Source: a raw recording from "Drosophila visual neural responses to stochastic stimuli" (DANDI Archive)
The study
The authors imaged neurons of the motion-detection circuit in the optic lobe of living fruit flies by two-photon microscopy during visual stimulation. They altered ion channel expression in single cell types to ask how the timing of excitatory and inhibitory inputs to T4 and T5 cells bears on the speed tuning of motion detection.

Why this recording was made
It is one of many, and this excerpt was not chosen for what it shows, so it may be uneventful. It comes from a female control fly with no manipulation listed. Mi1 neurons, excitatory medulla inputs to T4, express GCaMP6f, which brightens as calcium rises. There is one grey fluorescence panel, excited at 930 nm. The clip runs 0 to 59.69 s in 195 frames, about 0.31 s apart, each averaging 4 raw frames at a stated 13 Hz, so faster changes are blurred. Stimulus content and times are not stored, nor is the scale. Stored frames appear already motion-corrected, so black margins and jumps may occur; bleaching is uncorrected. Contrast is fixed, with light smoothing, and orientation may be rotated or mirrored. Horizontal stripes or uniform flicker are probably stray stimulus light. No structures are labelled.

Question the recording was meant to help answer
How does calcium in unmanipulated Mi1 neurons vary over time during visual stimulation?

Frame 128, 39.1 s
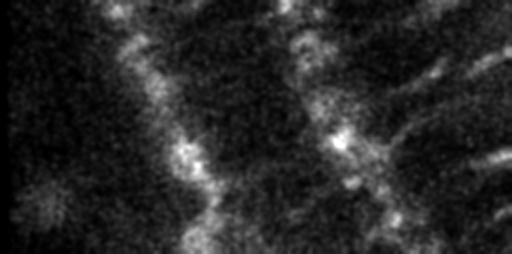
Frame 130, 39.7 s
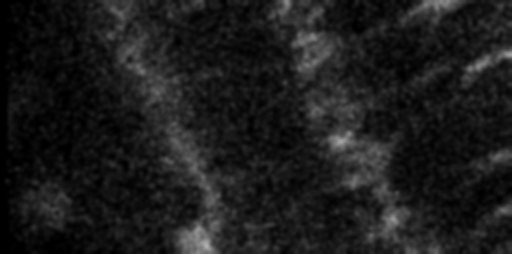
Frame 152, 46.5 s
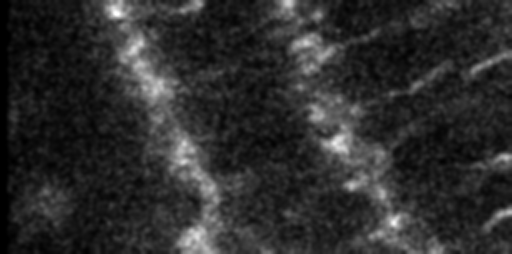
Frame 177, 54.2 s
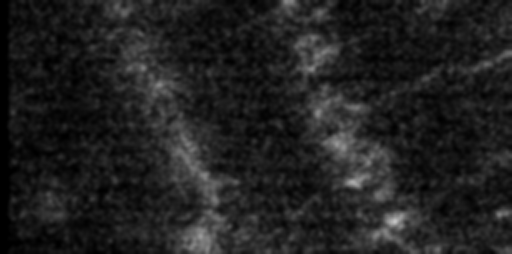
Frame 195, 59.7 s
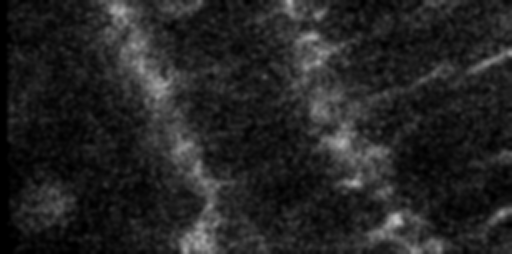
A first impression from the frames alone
Mi1 calcium changes from brief transients to a sustained, fluctuating state as background light steps up. Seen: before 41 s, four transients of about 1-2 s return to a similar low level (4.0, 13.5, 20.0, 28.9, 34.5, 40.9 s). At 41.5-41.8 s both layers jump, and most arbors then stay at about twice the low level or more until the clip ends. The background rises and becomes striped in the same frames. Later images show a fairly even, patchy rise along both layers, without a saturating neurite as at 11.1 s. Known: Mi1 can hold a plateau during steady light, with a GABA-receptor contribution (PMC6845231). Inference: a new, brighter or continually fluctuating stimulus may drive many columns at once. Confounds: added stray light, sharper focus and brightening of the soma-like body.

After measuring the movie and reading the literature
Motion-circuit neurons stay active after stimulus light appears
In one fly, Mi1 nerve cells that had shown occasional short calcium bursts jumped, within about a third of a second of stray stimulus light appearing, to about 2.5 times their resting signal and stayed up for the remaining 18 seconds, a pattern that fits the known lasting response of these cells to light but was not seen in the one other recording that could test it.

Against first: one event in one control fly supports this finding, no stimulus log or second marker exists, and the only other recording with a light onset, a cacophony RNAi fly, shows no lasting rise in 0 of 43 bright tiles. Its genotype and view differ, so it neither replicates nor settles the matter. Cause is therefore inferred.

What is seen is solid. For 41 s both Mi1 layers sit at a low level broken by bursts peaking at 11.4, 23.4, 31.7 and 39.1 s, with a fifth decaying at the start; they reach 3.3 to 4.1 times quiet and last 0.6 to 1.5 s at half height. At 41.5-41.9 s the arbor mean goes from 108 to 239 to 328 in successive frames while background goes from 26 to 51 to 67. The arbors then hold a median of 2.5 times quiet, never below 1.7 times, to the clip's end. All 18 of 18 layer segments rise, 1.8 to 3.1 times, whether background is taken from the left edge or from the gap between layers. The rise is no steeper than an earlier burst; the persistence is what differs.

Could processing produce it? Motion correction shows no step. Four-frame averaging and one fixed contrast can blur timing to 0.31 s but cannot create a lasting rise. Excerpting hides what happens after 59.7 s, so 'sustained' means 18 s. Detector gain is unchanged and the arbor pattern is scaled rather than offset. Unequal segment ratios argue against laser power. A small depth change is not excluded: the soma-like body brightens and a fine-scale metric shifts slightly.

After the step Mi1 is lower in striped stretches than in others (263 vs 302), but only two cycles are available. The sign agrees in three of four other movies tested, none individually significant. That these are grey and flicker epochs is inference.

The natural explanation is a display onset driving an ON neuron to a peak and plateau. The nearest opened paper, PMC6845231, reports exactly that form in Mi1 with GCaMP6f and 5 s flashes, and PMC13211874 reports it again. Little is left as new. The source paper could not be opened.

The less ordinary feature is the earlier bursts without detectable stray light. An apparent loss of synchrony after the step proved to be a comparison artefact, since burst-free frames are less correlated still (0.41). Whether light suppresses bursts cannot be decided from 18 s.

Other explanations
1. Additive stray light only: under 2%. FOR: background and stripes rise together. AGAINST: 18 of 18 segments stay 1.8-3.1x under two background subtractions.
2. Laser power or detector gain change: about 4%. FOR: simultaneous global rise, pattern scaled. AGAINST: noise slope unchanged (rules out detector gain, not laser power); segment ratios differ far more than sampling error allows for one common factor (chi-square per degree of freedom 13.5, frames treated as independent, so overstated).
3. Focus or depth shift: about 6%. FOR: soma-like body brightens, fine-scale metric 0.36 vs 0.33. AGAINST: burst frames give 0.32 as well, mid-scale contrast and map unchanged, no registration step, exact coincidence with the light.
4. One-photon excitation of GCaMP by the display: under 2%. It would not be focused by the scan, so could not give a sharp arbor image (inference from optics).
5. Spontaneous or behavioural state change coinciding with the light: about 8%. FOR: bursts of similar steepness occur without detectable stray light, and Mi1 ignores the onset in rec_15983113. AGAINST: coincidence within one frame, and no earlier burst persists beyond about 1.5 s at half height.

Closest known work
Nearest: PMC6845231 (passages opened). Same: GCaMP6f in Mi1, two-photon; the ON step of a 5 s full-field flash gives a transient that decays to a plateau within 2 s; the GABA receptor Rdl contributes. Differs: known stimulus, averages over flies, 5 s of steady light rather than 18 s of unknown stimulus.
PMC13211874 (passages opened). Same: Mi1 GCaMP6f shows a transient at light onset, then a sustained plateau, returning to baseline at light offset. Differs: C2 silencing study, known flashes.
PMC11450186 (passages opened): luminance gain control in Tm neurons; no Mi1 result in the passages returned.
Left as new: nothing beyond a longer, single, unlogged example.

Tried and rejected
- Additive light as the cause: rejected by two background subtractions.
- Detector gain change: rejected by noise slope. Laser power: only disfavoured, by unequal segment ratios.
- Registration jump: rejected.
- Shot noise as the source of post-step fluctuation: rejected; split-half r = 1.00, inner-outer r = 0.82, though shared background error could contribute.
- Desynchronisation after the step: rejected as a comparison artefact; quiet-only correlation is 0.41.
- Replication at the onset in rec_15983113: not found, 0 of 43 tiles.
- Stripe coupling as a general rule: not established; no other movie is individually significant and rec_15982788 has the opposite sign.
- Print search for spontaneous Mi1 activity in the dark: nothing relevant; a limited search.

